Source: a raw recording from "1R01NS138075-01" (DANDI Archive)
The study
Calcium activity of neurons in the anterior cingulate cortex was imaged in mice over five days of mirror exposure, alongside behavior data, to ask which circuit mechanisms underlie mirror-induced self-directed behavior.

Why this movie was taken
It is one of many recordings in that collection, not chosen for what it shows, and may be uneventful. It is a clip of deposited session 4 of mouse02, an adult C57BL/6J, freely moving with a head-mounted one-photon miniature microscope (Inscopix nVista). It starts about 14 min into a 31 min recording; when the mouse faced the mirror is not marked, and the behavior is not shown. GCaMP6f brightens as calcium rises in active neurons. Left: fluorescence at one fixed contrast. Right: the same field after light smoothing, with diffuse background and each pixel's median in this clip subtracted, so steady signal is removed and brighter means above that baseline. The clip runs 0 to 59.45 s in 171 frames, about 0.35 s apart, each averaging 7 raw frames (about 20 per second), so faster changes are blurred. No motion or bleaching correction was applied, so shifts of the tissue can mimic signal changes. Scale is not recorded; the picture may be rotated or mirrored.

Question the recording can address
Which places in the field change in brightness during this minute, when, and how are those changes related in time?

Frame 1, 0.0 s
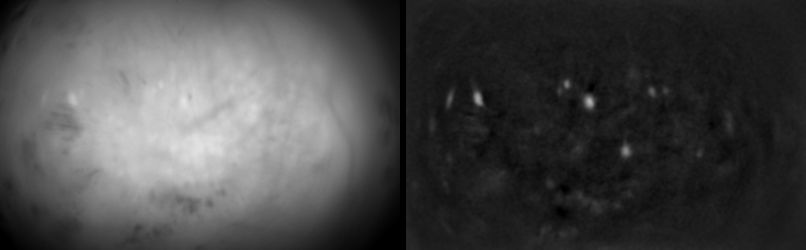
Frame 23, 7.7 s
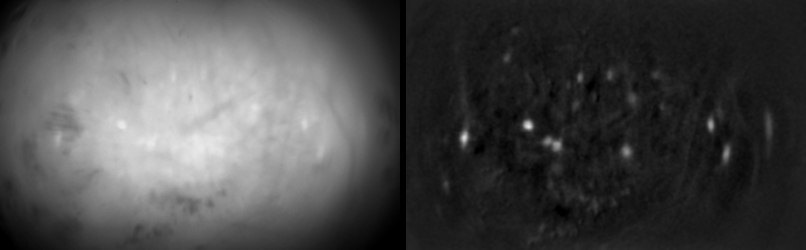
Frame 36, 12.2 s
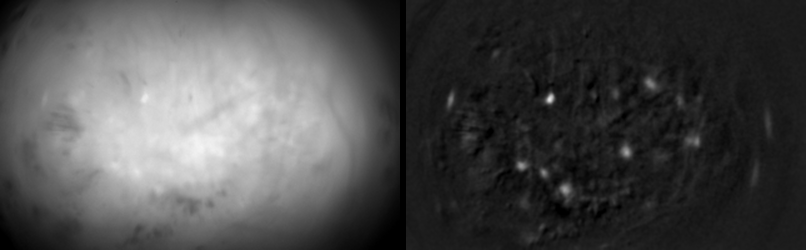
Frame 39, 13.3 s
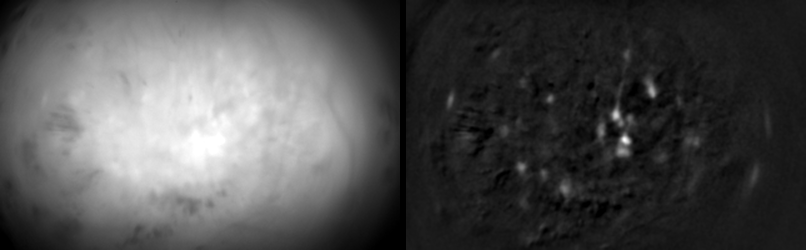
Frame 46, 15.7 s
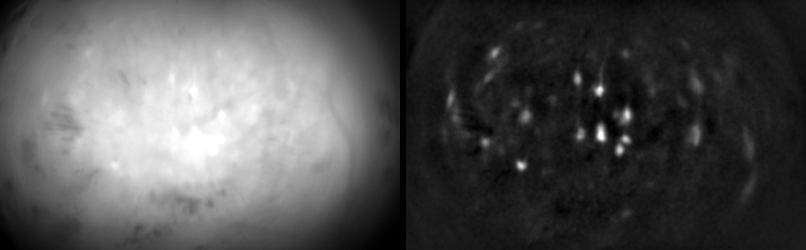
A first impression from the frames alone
What looks like one long-firing central cell is probably a relay among overlapping neurons. Seen: the persistently bright central cell keeps one position from 0.0 to 12.2 s. At 13.3 s the source there looks broad and flattened. By 15.0 s the bright body lies roughly half a soma width to one side and nothing remains at the old spot, while the cell touching it above has not moved. By 18.5 to 20.3 s the bright body is displaced a little further in the same direction and tilted. From 23.8 to 35.7 s a source sits further along that same line. Inference: at least three overlapping cells take over in turn, and the tilted body may be a blend of two. The notes recorded a touching pair and continued firing but did not separate the early cell from its successor. Either local competition or successive inputs could do this. A single region of interest would merge them into a false long response.

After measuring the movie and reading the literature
One bright spot is at least three overlapping neurons
A bright spot that looks like one neuron active for about 26 seconds and drifting sideways is at least three overlapping sources, probably separate neurons, active at different times, and there is no evidence that one hands over to the next more often than chance.

One test the finding asked for, fitting the whole 31 min session, cannot be run: only one minute is available. The decay test for local suppression was run and is inconclusive.

In this one-photon recording of mouse cingulate cortex, one central spot looks like a neuron that stays active for about 26 s and slides sideways. It is at least three sources. After motion correction it occupies three places: A until about 13 s; B, 6.7 pixels away, from about 12.6 s and again at 58 s; F, 5.6 pixels beyond on a bent line, from about 17.5 s and again, without the others, at 31.5-37 s. Neighbour C stays put; other neighbours hop in their own directions rather than together. Three footprints plus C fit each epoch far better than two, and the tilted body at 18.5 s is B and F glowing together. Factorisation without preset places finds the same three. That they are separate neurons is inferred from separate timing and similar compact shape.

Why they follow one another is untested. Handovers between cells 3-9 pixels apart number 9 of 154 run pairs here, against 6.6 expected by random time shifts; the three other movies give 4, 14 and 2 against 3.4, 13.5 and 2.0. Shifting the three traces at random makes a similar chain in 17% of trials. In session 1 of the same mouse, F is active for about 12 s without B, then B and F rise together. So a special relay is not needed.

Some results point the other way. B and C start together, more closely than under any circular shift, as the whole field brightens, so a shared input at 12.6 s is plausible. A and F are weakly anticorrelated. A's final decline (tau 1.46 s) is a little faster than earlier ones (1.7-2.0 s), but a half-pixel change in B's footprint moves it between 1.0 and 2.0 s. These leave competition or successive inputs open for this spot, without evidence for either.

Averaging 7 raw frames blurs onset order within 0.35 s but cannot create three repeatable positions. One-photon projection is what overlaps the cells. Background subtraction and clipping can bias A beside bright B; clipped pixels were masked. A one-minute excerpt may make a rare coincidence look like a sequence.

The practical warning holds: the summed fits stay above threshold as one run over frames 1-75, against 1-43, 37-65 and 51-75 (short gap) for A, B and F. But this hazard and its remedy are standard (PMC5871355; PMC8815790); only this instance is new. The record does not mention it, and no paper from the dataset was found.

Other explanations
1. One cell moved by in-plane tissue shift: about 1%; motion is too small, neighbours do not share a displacement, and B and F return to their own places.
2. Focus shift exchanging depths: about 3%; would need many neighbours to change together. No depth data.
3. Shared or successive inputs: about 15%; supported by the B-C co-onset and the brightness rise; behaviour is not shown, so untestable here.
4. Local competition: about 3%; decay test inconclusive, A-F correlation weakly negative, B and F co-active in both clips, no excess of handovers.
5. Background-subtraction halo of B hiding A: can bias A in frames 38-46, cannot explain A staying near zero after B fades.
6. Soma and process of one neuron: about 4%; bodies are compact and similar in size, and each appears without the others.
7. A separate tilted fourth cell: not needed (7.8 to 7.5), not excluded.

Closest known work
PMC5871355 (opened, passages), nearest: CNMF-E for one-photon microendoscopic video. Same: says high spatial overlap is intrinsic, that ROI analysis does not demix overlapping neurons, and shows two overlapping neurons separated. Differs: a method, not this dataset.
PMC8815790 (opened, passages): neighbouring cells put false transients in a neuron's trace. Same hazard; method paper.
PMC12933062 (opened, passages): finds no clustering of nearby CA1 place cells and notes bleed-through as a possible cause of earlier neighbour effects. Different region and question.
Left as new: only this particular instance in this clip.

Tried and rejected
Registration as cause (three windows agree near the switch to about 0.2 px; a first script failed on a library argument). Two sources; a fourth tilted source. Decay of A as evidence against suppression: I first read it as no faster than before; injected decays and shifted templates show it is inconclusive. Independence from low correlations: A-B and B-F are ordinary under shifts, but B-C is not. Excess of near handovers. Repeat of the order in session 1: template offset was chosen by hand, rms reaches 23 at frames 95-97, and A's fit reaches 57-63 at frames 75-81, where the frames show a source about 5 px away. Three-footprint fits over the whole 31 min session, which the first reader asked for, cannot be run: only this minute is available.

